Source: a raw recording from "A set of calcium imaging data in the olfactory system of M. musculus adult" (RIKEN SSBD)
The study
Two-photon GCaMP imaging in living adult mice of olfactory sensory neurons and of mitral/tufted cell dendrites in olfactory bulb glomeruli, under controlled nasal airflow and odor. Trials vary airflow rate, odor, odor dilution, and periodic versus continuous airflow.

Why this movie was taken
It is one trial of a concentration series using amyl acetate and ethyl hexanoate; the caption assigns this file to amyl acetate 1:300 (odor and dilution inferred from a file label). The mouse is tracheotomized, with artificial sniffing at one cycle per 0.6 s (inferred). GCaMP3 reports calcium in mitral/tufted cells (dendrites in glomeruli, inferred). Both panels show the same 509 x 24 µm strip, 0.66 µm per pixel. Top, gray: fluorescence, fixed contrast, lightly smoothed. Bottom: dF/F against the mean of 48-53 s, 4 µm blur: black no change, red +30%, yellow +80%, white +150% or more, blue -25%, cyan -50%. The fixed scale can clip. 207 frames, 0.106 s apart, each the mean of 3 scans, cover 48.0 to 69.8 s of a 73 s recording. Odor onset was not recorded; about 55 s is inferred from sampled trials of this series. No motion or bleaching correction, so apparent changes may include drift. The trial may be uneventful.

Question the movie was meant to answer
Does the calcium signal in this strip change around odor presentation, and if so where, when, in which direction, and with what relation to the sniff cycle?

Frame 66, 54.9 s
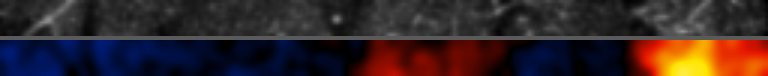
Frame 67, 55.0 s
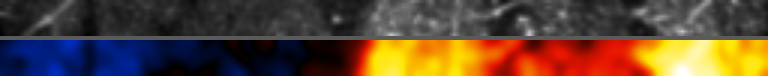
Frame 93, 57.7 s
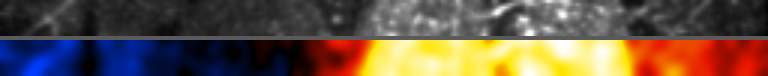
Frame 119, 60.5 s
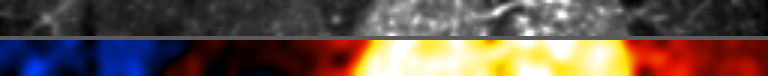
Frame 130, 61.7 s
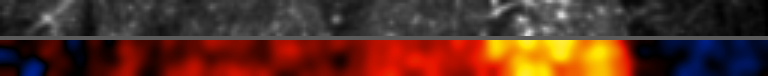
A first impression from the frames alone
The first responder fades during odor, falls below baseline at offset and then switches back on. Seen: this block rises first (54.9 s), peaks near 150% at 55.5 s, fades to about 28% sniff peaks by 60.4 s and is about 8% below baseline at 62.0 s. It returns to about 20% at 62.3 s and 50% at 62.8 s on successive sniffs, and is still fading at 67.4 s. Established: strong stimulation can adapt sensory neurons or drive them into depolarization block. Inference: early onset, collapse under maintained odor and recovery when odor clears would fit a sensitive receptor overdriven at this dilution, whose neurons fire again as concentration falls back into range. Feedback inhibition followed by rebound is the main rival. Its pre-odor lead in the airflow rhythm weakens early onset as evidence of sensitivity.

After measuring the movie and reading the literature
Early smell responder fades, goes silent, then restarts
In one mouse trial, a small patch of brain cells that answered a smell first faded while the smell apparently stayed on, fell briefly silent around its end, and about a second later pulsed with each sniff again, more strongly than before the smell; why is untested.

The tests that would decide the cause (other dilutions, sensory-axon imaging, GABA block, an odor monitor) could not be run. What follows is one block in one trial of one mouse.

Mitral and tufted cells carry a smell's signal out of each glomerulus. Here the right-end block rises first, by less than a frame, peaks at 55.5 s, and fades with a time constant near 2 s. Clipping exaggerates the steadiness of its neighbours, so I checked the gray panel: the block's two parts lose 86% and 87% between 56 and 60.4 s, the middle and right-middle blocks 16% and 11%. At 61.8 s the block falls about 5% below baseline, beyond its pre-odor range, in 11 of 12 columns. Its sniff rhythm nearly vanishes for one cycle, but similar quiet windows occur before odor in the other trial, so I do not lean on that. Sniff-locked peaks then return (0.20, 0.51, 0.62, 0.60), in 12 of 12 columns, and fade through 69 s.

Motion, repeated frames, averaging and clipping do not explain this. A common burst at 61.0-61.2 s appears in both trials, a second before the restart.

Sniff phase is 40-45 deg early at first, slides back during the fade, and returns to about its pre-odor value at restart. A simulated fade at constant phase shifts the fit by at most 1 deg. This suits strong drive that weakens, as if input adapts and resumes when odor clears. A review predicts such brief responses in the most sensitive glomeruli.

Much speaks against claiming it. In ethyl hexanoate this block loses half or more of its rhythm without being excited, so it can be suppressed without overdrive. Its clean-air rhythm already leads the other excited blocks, so early onset does not show sensitivity. Both of those blocks have late second phases, and right-middle turns half a cycle, suggesting lingering or altered odor. Imaging found output adapting more than input. But inhibition by the two visible neighbours fits poorly, because the block dips as one collapses and restarts while the other is high.

I put input adaptation or block at about 45%, bulbar inhibition at 38%, delivery at 12%, artefact or airflow at 5%. Depolarization block specifically is untested.

The nearest paper opened, PMC8474650, reports ON-plus-OFF output glomeruli in 28 of 500 measurements. What is left as new is the fade, dip and sniff-locked restart with phase shifts, in one trial. The source paper and Lecoq 2009 could not be read. I rate it a new case of a known kind.

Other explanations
1. Inhibition in the bulb with later release, about 38%. For: the block loses rhythm in ethyl hexanoate without excitation; left blocks are suppressed in odor; output adapts more than input and complex responses were absent from input in PMC8474650. Against: the block dips as mid collapses and restarts while right-mid is about +0.9, so simple inhibition by these two fits poorly. Unseen or slow inhibition is untested. 
2. Changing odor delivery or residual odor in another sniff phase, about 12%. For: right-mid turns half a cycle and rises with the block at 62-63.5 s. Against: mid is flat then, and mid and right-mid largely hold during the fade. It could shape the restart even if not the fade. 
3. Valve or airflow transient, about 3%. A common burst at 61.0-61.2 s exists in both trials, but the restart starts about a second later and lasts over 6 s. 
4. Motion, focus, bleaching, clipping or bleed-through, about 2%. Shift at most 0.2 px, signal recovers, the gray panel repeats the fade, restart is 160 deg from right-mid.

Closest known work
Nearest opened: PMC8474650 (passages). Same: output glomeruli adapt more than input, and 28 of 500 two-photon output measurements had both ON and OFF responses. Differs: repeated 3 s pulses; the passages read do not describe a fade through silence to a sniff-locked restart. Left as new: only that sequence with its phase shifts, in one trial. 
PMC8369031 (passages): review; predicts very transient responses in the most sensitive glomeruli, mostly from isolated cells. No offset restart in the passages read. 
PMC3578271 (passages): OFF responses in juxtaglomerular cells and 2% of responding glomerular regions, with an isoamyl acetate example; other cells and dyes. 
PMC11908152 (passages): non-monotonic concentration responses in mitral/tufted glomeruli, said not to be rapid adaptation. 
PMC6597857 (passages): artificial inhalation in tracheotomized mice, 0.25 Hz. 
PMC5890244 (passages): sister cells of one glomerulus; nothing on OFF restart in passages read. 
PMC6666444 (Lecoq 2009; not available): closest by title, not read.

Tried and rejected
- Motion: at most 0.2 display px in block; identical frames: none. 
- Clipping: affects the early peak and hides part of the neighbours' change; the gray panel confirms unequal fade. 
- Averaging 3 scans: frames are 0.106 s against a 0.6 s sniff. It blurs onset and lowers sniff amplitude, but cannot make a 2 s fade, a restart or a block-specific phase shift. 
- Trend or fading envelope shifting fitted phase: simulated, at most 1 deg. 
- dF/F normalization: detector offset not subtracted, so percentages are not absolute; direction and timing also appear in the gray panel. 
- Excerpt: 48.0-69.8 s of 73 s; the return to baseline is not fully shown. The narrow strip may miss the glomeruli that inhibit the block. 
- Silent cycle as a firm finding: downgraded, since low-rhythm windows also occur before odor in the other trial. 
- Offset burst and bleed-through as explanations: rejected by timing and phase. 
- Early onset as evidence of sensitivity: rejected, because the pre-odor rhythm already leads by 55-75 deg (far1 against mid and right-mid). 
- One glomerulus or two: not settled; far1 and far2 share a time course.

